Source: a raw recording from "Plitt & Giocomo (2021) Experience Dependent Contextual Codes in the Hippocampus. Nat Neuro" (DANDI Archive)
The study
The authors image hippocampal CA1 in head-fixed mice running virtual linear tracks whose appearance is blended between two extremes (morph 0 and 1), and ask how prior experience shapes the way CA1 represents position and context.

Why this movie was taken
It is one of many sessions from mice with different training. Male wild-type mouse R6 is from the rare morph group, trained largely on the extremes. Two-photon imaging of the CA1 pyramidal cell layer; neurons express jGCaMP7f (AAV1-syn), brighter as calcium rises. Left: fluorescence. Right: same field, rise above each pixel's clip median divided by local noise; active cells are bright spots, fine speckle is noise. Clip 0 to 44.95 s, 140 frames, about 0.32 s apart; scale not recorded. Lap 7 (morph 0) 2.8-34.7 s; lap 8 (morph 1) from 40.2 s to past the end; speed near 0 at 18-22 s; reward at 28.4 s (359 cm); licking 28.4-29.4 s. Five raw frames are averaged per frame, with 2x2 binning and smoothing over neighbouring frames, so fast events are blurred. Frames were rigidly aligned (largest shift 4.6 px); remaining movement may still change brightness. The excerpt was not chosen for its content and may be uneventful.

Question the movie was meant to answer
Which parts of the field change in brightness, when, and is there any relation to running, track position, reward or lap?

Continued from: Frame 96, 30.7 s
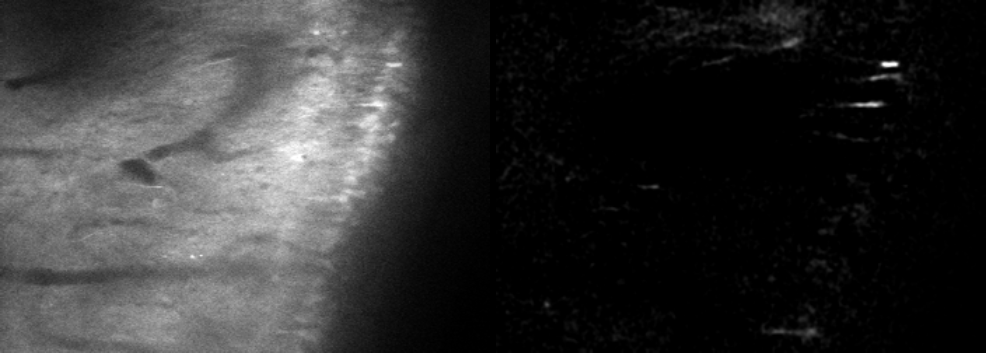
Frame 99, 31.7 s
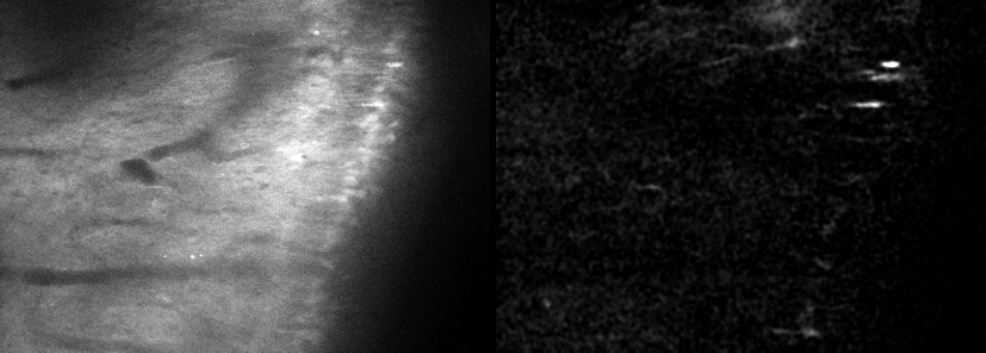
A small group of neighbouring border neurites keeps its calcium high more than 2 s after the last recorded lick, so its activity outlasts the reward period. The compact outer ends stay bright, while the thin inner part of one dims. This fits continued spiking in cell bodies or thick dendrites as finer branches clear calcium, although fine branches also leave focus first. The process between the two brightest ends, which joined near 30.1 s, strengthens clearly and stands well above noise by 31.7 s, so another cell or branch is being recruited after reward.

Weak speckle meanwhile spreads across most of the tissue, clearly from 31.4 s, reversing the earlier decline. It has no cellular outline, and by 31.7 s the straight process beside the vessel gives way to a curved one, as it did near 18 s. That repeat points to a small focal shift, though weak arousal-linked input could add to it. The same shift may explain why the deep oblique process lengthens near 31.4 s, while the haze beside it persists.

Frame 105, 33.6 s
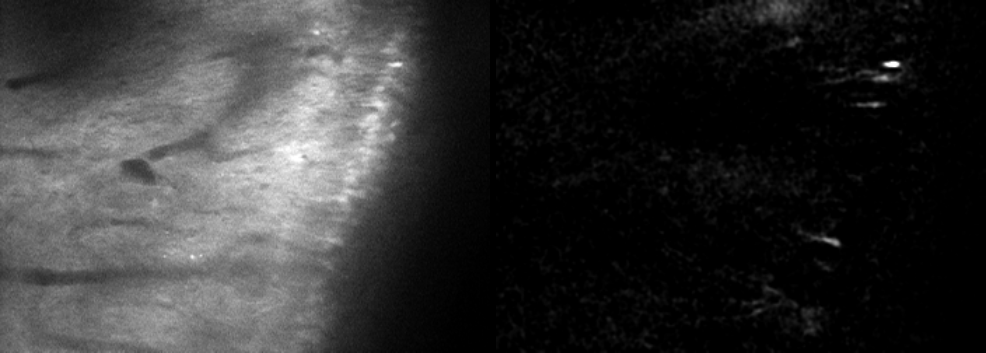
Calcium activity is being handed along the tissue border as lap 7 nears its end, with one group of neurites partly quieting while another starts up. In the post-reward group, the brightest outer end stays strongly raised in both views, so its cell is probably still spiking. Its neighbour with the separate compact end loses calcium steadily and fades in the raw fluorescence too. The process between them gains thin inward branches from about 32.3 s, clearest near 33.0 s, before its outer part dims.

Farther along the border, a short tapering process appears at about 32.3 s and strengthens through 33.6 s, while a finer branching neurite emerges beyond it. Both rise as the widespread speckle falls, most steeply after 33.3 s, so local dendritic calcium entry is plausible. However, the curved process beside the vessel vanishes by 32.7 s, so refocusing may contribute to both changes. The new activity starts about 3 s after licking ended, making a direct reward response less likely; end-of-track position remains possible.

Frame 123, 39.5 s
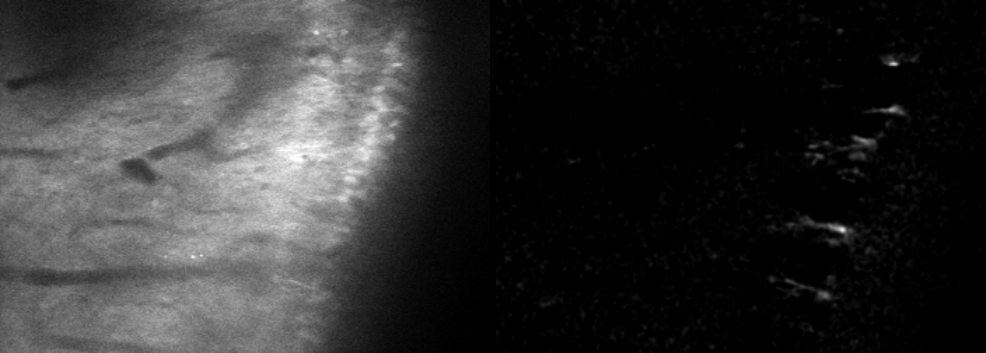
Between laps, a new set of border neurons takes over as the cells active around the end of lap 7 go quiet. The tapering process peaks near 34.6 s, then loses calcium to a small remnant by 36.5 s. Of the post-reward group, only the brightest end persists, slowly dimming.

Between these groups, a neurite absent at 34.6 s is bright by 35.6 s and gains inner branches over the next 2 s; a neighbouring body joins by 37.5 s. Both remain raised for seconds, probably through repeated spiking, as the inner branches thin. Another cell emerges by 38.5 s. By 39.5 s a body beside the old remnant brightens steeply along a process faintly visible since 37.5 s, and a fine branch farther along appears in the raw fluorescence too.

The inland neuropil meanwhile quiets. The travelling band has reached the edge of the field and fades there, while a weaker haze shows near 34-36 s in the strip where the band was seen before lap 7, as if a second, fainter event had begun there. Both are gone by 38.5 s, so the border rise is not tissue-wide.

Lap 8 has not begun, so morph 1 cannot explain this recruitment; lap end or shared between-lap input could. Late speckle beyond the labelled edge and a fuller vessel suggest some refocusing.

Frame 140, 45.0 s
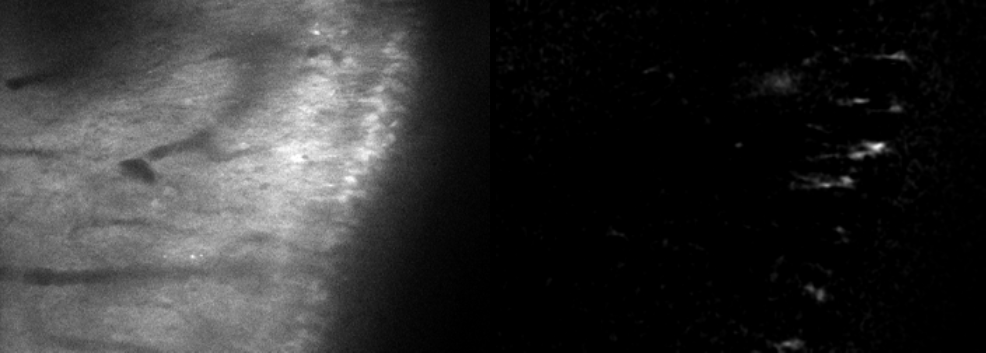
Activity passes from the between-lap border cells to another cluster as lap 8 begins. A body with only faint signal nearby at 39.5 s brightens by 40.4 s and stays strong through 43.0 s; its neighbour sharpens by 41.4 s. Their inward processes become clear at 42.0-43.0 s, after the bodies. Both bodies also stand out in the raw fluorescence, suggesting continued spiking with calcium building in dendrites, though refocusing could add to the delay. By 44.0 s the first body dims while its processes remain, and an adjoining outer element strengthens.

A branched neurite fires only briefly near 40.4 s. The body that surged at 39.5 s fades over 4 s, but another between-lap cell persists, dimming late. A small, weak haze appears from 42.0 s close to the border, in a different strip from both the between-lap haze and the neuropil band that opened lap 7. The start of a lap therefore does not bring back the same neuropil, although the two laps also differ in morph.

The repeated bodies outside inward processes suggest an obliquely cut pyramidal layer with dendrites. The turnover spans the start of lap 8, but one morph 1 start cannot separate context from position or running.

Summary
CA1 pyramidal neurons combine CA3 and entorhinal input on their dendrites; spikes open calcium channels, and jGCaMP7f reports the resulting calcium. Two kinds of activity run side by side here. At the tissue border, where bodies with inward processes suggest an obliquely cut pyramidal layer, calcium stayed sparse and moved between small groups: a forked pair before lap 7, a compact spot from about 1 s that faded between 15 and 19 s, other cells near 12-16 s, 18 s, 23-26 s and 25-35 s, then between laps (35-40 s) and into lap 8. Many stayed bright for seconds, probably through repeated spiking. Inland, a band of deep fibres and haze, about an eighth of the field's length wide, travelled parallel to the border almost steadily, at about 1.3% of that length per second, covering nearly half the field between 0 and 34 s. It flared near 0, 8, 11-15, 22 and 29 s, each time in a new strip. Around 2.3-3.9 s, vessel outlines and tissue brightness shifted and recovered together, so that flare was probably mostly movement.

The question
Partly. The movie shows where and when brightness changes. Border cells fire in succession (12, 18, 24, 27, 36, 40, 43 s), in no simple spatial order. The neuropil band moves continuously, and its advance is not explained by lap onset, running or reward: it was present before lap 7, progressed between the start and end of the stop, and began its reward-time flare before reward. It tracks elapsed time as well as track position, and lap 8 did not restart it at the same place, so a position code is unlikely but not excluded. Lap onset coincides with movement. Border cells active at reward had begun earlier. The transient at 23.3 s is a place-field candidate, but the border neuron active from 12 s probably fired again at 25-28 s. With one complete lap and only the start of another, position, context and running cannot be separated for border cells.

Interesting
1. The travelling band resembles the aberrant calcium "microwaves" reported in CA1 after synapsin-driven AAV expression of GCaMPs, including jGCaMP7f: spatially confined, plateau-like and slow, 5-25 µm/s, and not seen with a sparser CaMKII-Cre approach (PMC11265795). This mouse received AAV1-syn-jGCaMP7f; no comparable band appears in clips from four mice expressing GCaMP6f through CaMKII-Cre. Tissue texture outside the band and vessel outlines are largely stable, which argues against drift. Confidence that it travels is high, that it is an expression artefact moderate, since indicator, promoter and field all differ. Longer recordings with the scale known, other syn-jGCaMP7f mice, a lower titre and field-potential recording would test it. Place coding in such fields needs caution.

2. Deep fibres usually fade before the haze nearer the border (14-18 s, 30.7 s), though both ends of the band rise and move together. They may be in-focus dendrites beside out-of-focus cells, or different inputs. Confidence is moderate that they differ, low about why. A z-stack and soma- or axon-targeted indicators would test this.

3. The compact spot stayed raised for about 16 s across running, with at most one fine process. It could be a tonically active interneuron, since the synapsin promoter is not restricted to pyramidal cells, or a broadly tuned or unhealthy pyramidal cell. Confidence is low. Interneuron markers, a z-stack and longer recording would decide.

